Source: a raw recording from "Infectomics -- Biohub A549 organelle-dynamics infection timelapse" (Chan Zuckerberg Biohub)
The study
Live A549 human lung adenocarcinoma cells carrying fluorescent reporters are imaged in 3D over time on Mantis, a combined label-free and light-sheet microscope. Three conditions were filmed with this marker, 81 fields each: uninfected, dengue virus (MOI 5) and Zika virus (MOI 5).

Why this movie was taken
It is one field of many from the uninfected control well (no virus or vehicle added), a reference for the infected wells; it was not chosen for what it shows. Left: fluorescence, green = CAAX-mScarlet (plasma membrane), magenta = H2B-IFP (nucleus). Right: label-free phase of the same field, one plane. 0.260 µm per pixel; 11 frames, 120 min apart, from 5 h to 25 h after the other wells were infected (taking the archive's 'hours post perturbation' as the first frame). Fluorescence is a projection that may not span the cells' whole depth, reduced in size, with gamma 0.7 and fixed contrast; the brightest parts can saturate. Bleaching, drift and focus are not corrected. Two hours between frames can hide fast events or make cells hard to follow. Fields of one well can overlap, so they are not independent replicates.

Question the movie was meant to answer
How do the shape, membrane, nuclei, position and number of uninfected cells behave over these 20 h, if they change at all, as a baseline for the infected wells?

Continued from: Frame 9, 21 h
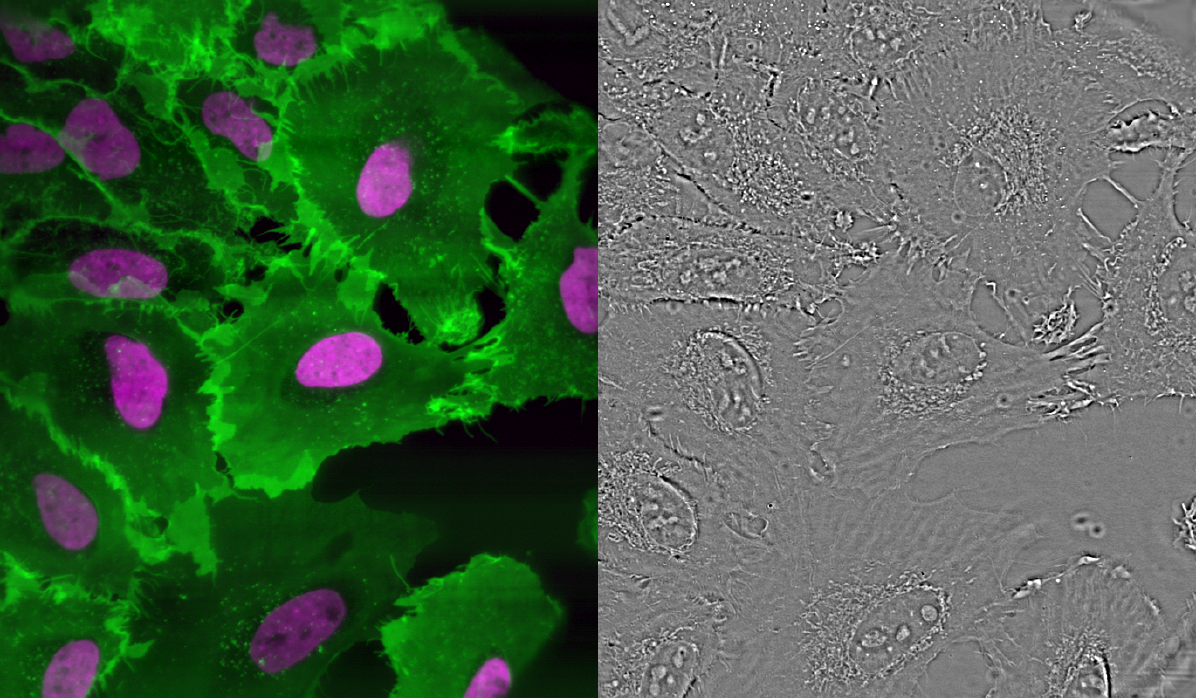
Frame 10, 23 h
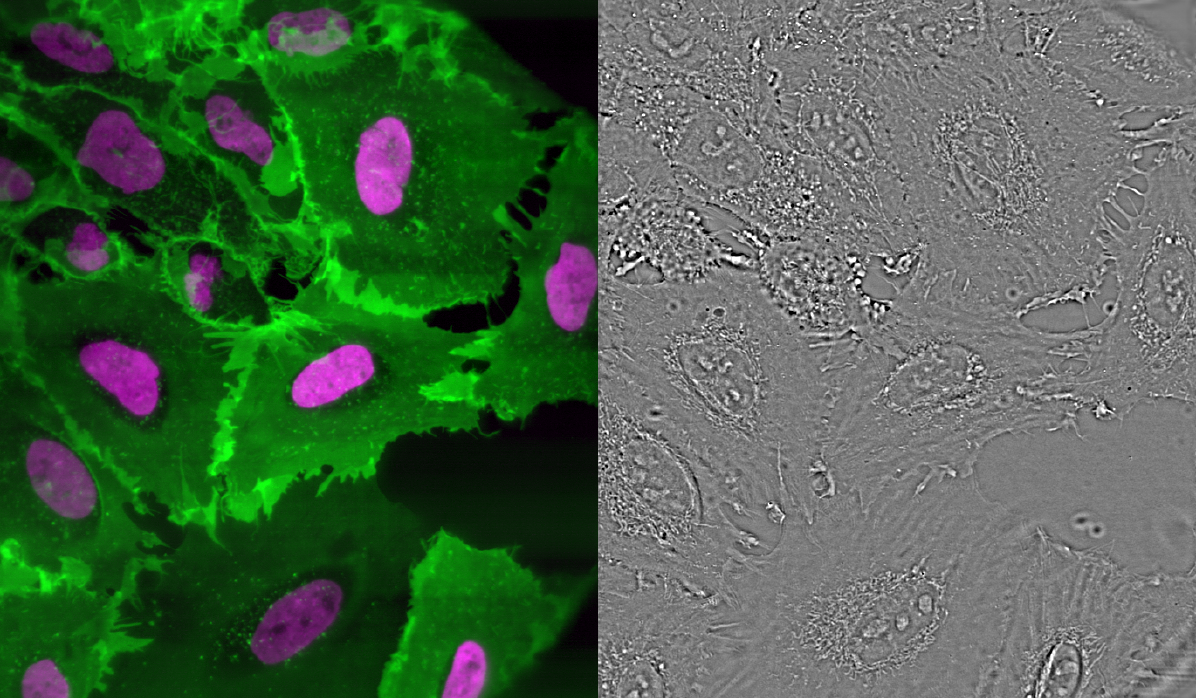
Another cell has probably divided, and this time the sisters are caught soon after anaphase. The elongated cell beside the central cell held one smooth nucleus of about 280 µm² with visible nucleoli at 21 h. Its place is now taken by two compact chromatin masses of about 100 µm² each, some 30 µm apart, each in a rounded, granular body in phase. The right one is a bar lying across the line joining the pair, as expected for sisters soon after anaphase. Mitosis in cultured human cells often takes about an hour, so rounding, segregation and cytokinesis would fit between frames. Death or arrival of two cells is less likely, but no spindle stage was caught.

Holes and strands border both probable daughters, suggesting they have not fully re-spread. A CAAX-rich spray of fibres fans from the right one toward its neighbours, probably adhesions or overlaps strained as the mother rounded.

Elsewhere closure continues: the upper cell now meets the cell right of centre along a nearly continuous seam, with one hole left at its right end, and lamellae advance into the large gap below. The central nucleus remains notched.

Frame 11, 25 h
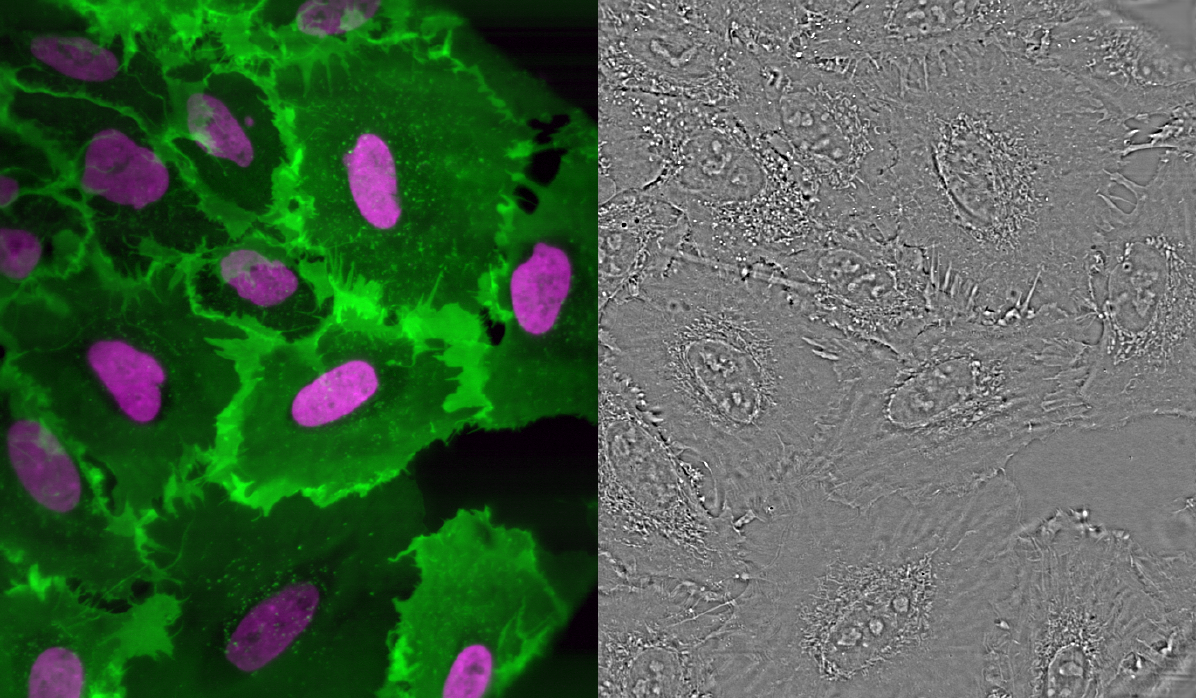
The probable daughters are completing mitotic exit, which strengthens the division reading. The right one now has a larger, smoother nucleus of about 210 µm² with nucleoli visible in phase, and its granular rounded body has flattened, as expected when chromatin decondenses and adhesion returns. Its sister is probably the nucleus now at the left edge, so the pair has moved from about 30 to at least 60 µm apart. A straight, thin line in phase runs between them with a dense knot near its middle, as a stretched intercellular bridge and midbody would look, though a retraction fibre is possible. The holes around them have closed, and CAAX-rich membrane overlies part of the right nucleus.

The right-hand cell has advanced, its nucleus moving inward, and with the upper cell and the cell right of the centre has closed most of their shared gap, leaving broad CAAX-rich bands, probably overlapping lamellae. The small H2B body that has stayed beside the lower of the two upper-margin nuclei since 21 h now stands clear of it, so it is probably a micronucleus rather than passing debris.

The central nucleus keeps its notch. Over 20 h, this uninfected field shows reversible spreading, neighbour exchange, immigration, three probable divisions and no clear death.

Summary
These uninfected A549 cells form a loose, motile sheet, in which protrusion, adhesion and contraction continually reset cell shape and contacts while the cells keep dividing. Rac-driven actin and myosin, known from other work, probably supply the forces; neither was imaged. At 5 h the cells were separated by gaps, several carried thick, CAAX-rich ruffles, and a rounded pair at the lower edge was probably late in mitosis; by 7 h it had re-spread as two cells. By 7 h the upper cell had flattened its ruffle into a lamella, and by 11 h retraction fibres and a taut, concave edge on the left marked pulling against adhesions. At 15 h the cell right of the centre contracted and its surface became rougher; by 17–21 h it had re-spread. From 17 h, spreading and immigration closed the upper-left gap, and overlapping lamellae narrowed others, although the large lower-right gap stayed partly open at 25 h. A cell at the upper margin probably divided by 21 h, leaving a likely micronucleus, and the elongated cell by 23 h, its daughter showing an interphase nucleus at 25 h. The central cell stayed in view with a deformable, repeatedly lobed nucleus. I saw no clear death.

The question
This movie answers the question partly. Shape and membrane changed clearly and reversibly (5, 11, 15 and 21 h): uninfected cells ruffle, contract, round up for mitosis, re-spread and leave fibres, so these features alone cannot indicate infection. Most nuclei stayed smooth ovals, but the central one was irregular from the start and newly divided nuclei could be lobed. Two other fields of this well also contain mitotic cells and irregular nuclei, so neither is peculiar to this one. Cells moved and swapped neighbours throughout. Visible nuclei rose from about 12 at 5 h to 15 at 25 h, cut ones included; three probable divisions (one under way at 5 h) and border crossing both contribute, so this is not a growth rate. Cell-free ground fell steadily. CAAX-mScarlet often looked dimmer in flattened cells; spreading, bleaching and focus cannot be separated. Total nuclear H2B between 9 and 25 h fell by about 60% in the central cell but hardly changed in its right-hand neighbour, so brightness is a poor baseline. One field gives no estimate of variation and no comparison with infected wells.

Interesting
1. Cells seem to overlap rather than stop at contact. Bright lamellae end sharply over dimmer neighbours, and CAAX-rich sheets cross parts of nuclei at 21 and 25 h. This could mean weak contact inhibition. I am fairly confident of overlap, but not of which cell lies on top. Full z-stacks of mixed, differently labelled cells, with E-cadherin staining, would test it.

2. The central nucleus spread from about 265 µm² at 5 h to 375 µm² at 11 h, when its outline was smoothest, was roundest at 13 h, lobed again at 15 h, and back near 270 µm² and notched at 25 h. It may have a soft or uneven lamina, or be indented by cytoskeleton; the change is clear, the cause is not. Membrane lines crossed it at 11 and 17 h without dimming H2B, so they do not explain the lobes. Lamin A/C and actin imaging, with myosin inhibition or lamin A/C re-expression, could separate these.

3. Short surface structures became about a quarter denser as the cell right of the centre contracted at 15 h and fell back after it re-spread. They may store membrane as microvilli or folds, as surface wrinkles do in neutrophils (PMC5575107); confidence is low to moderate. Faster 3D imaging with an actin marker, plus electron microscopy, could test whether their number falls as spread area grows.

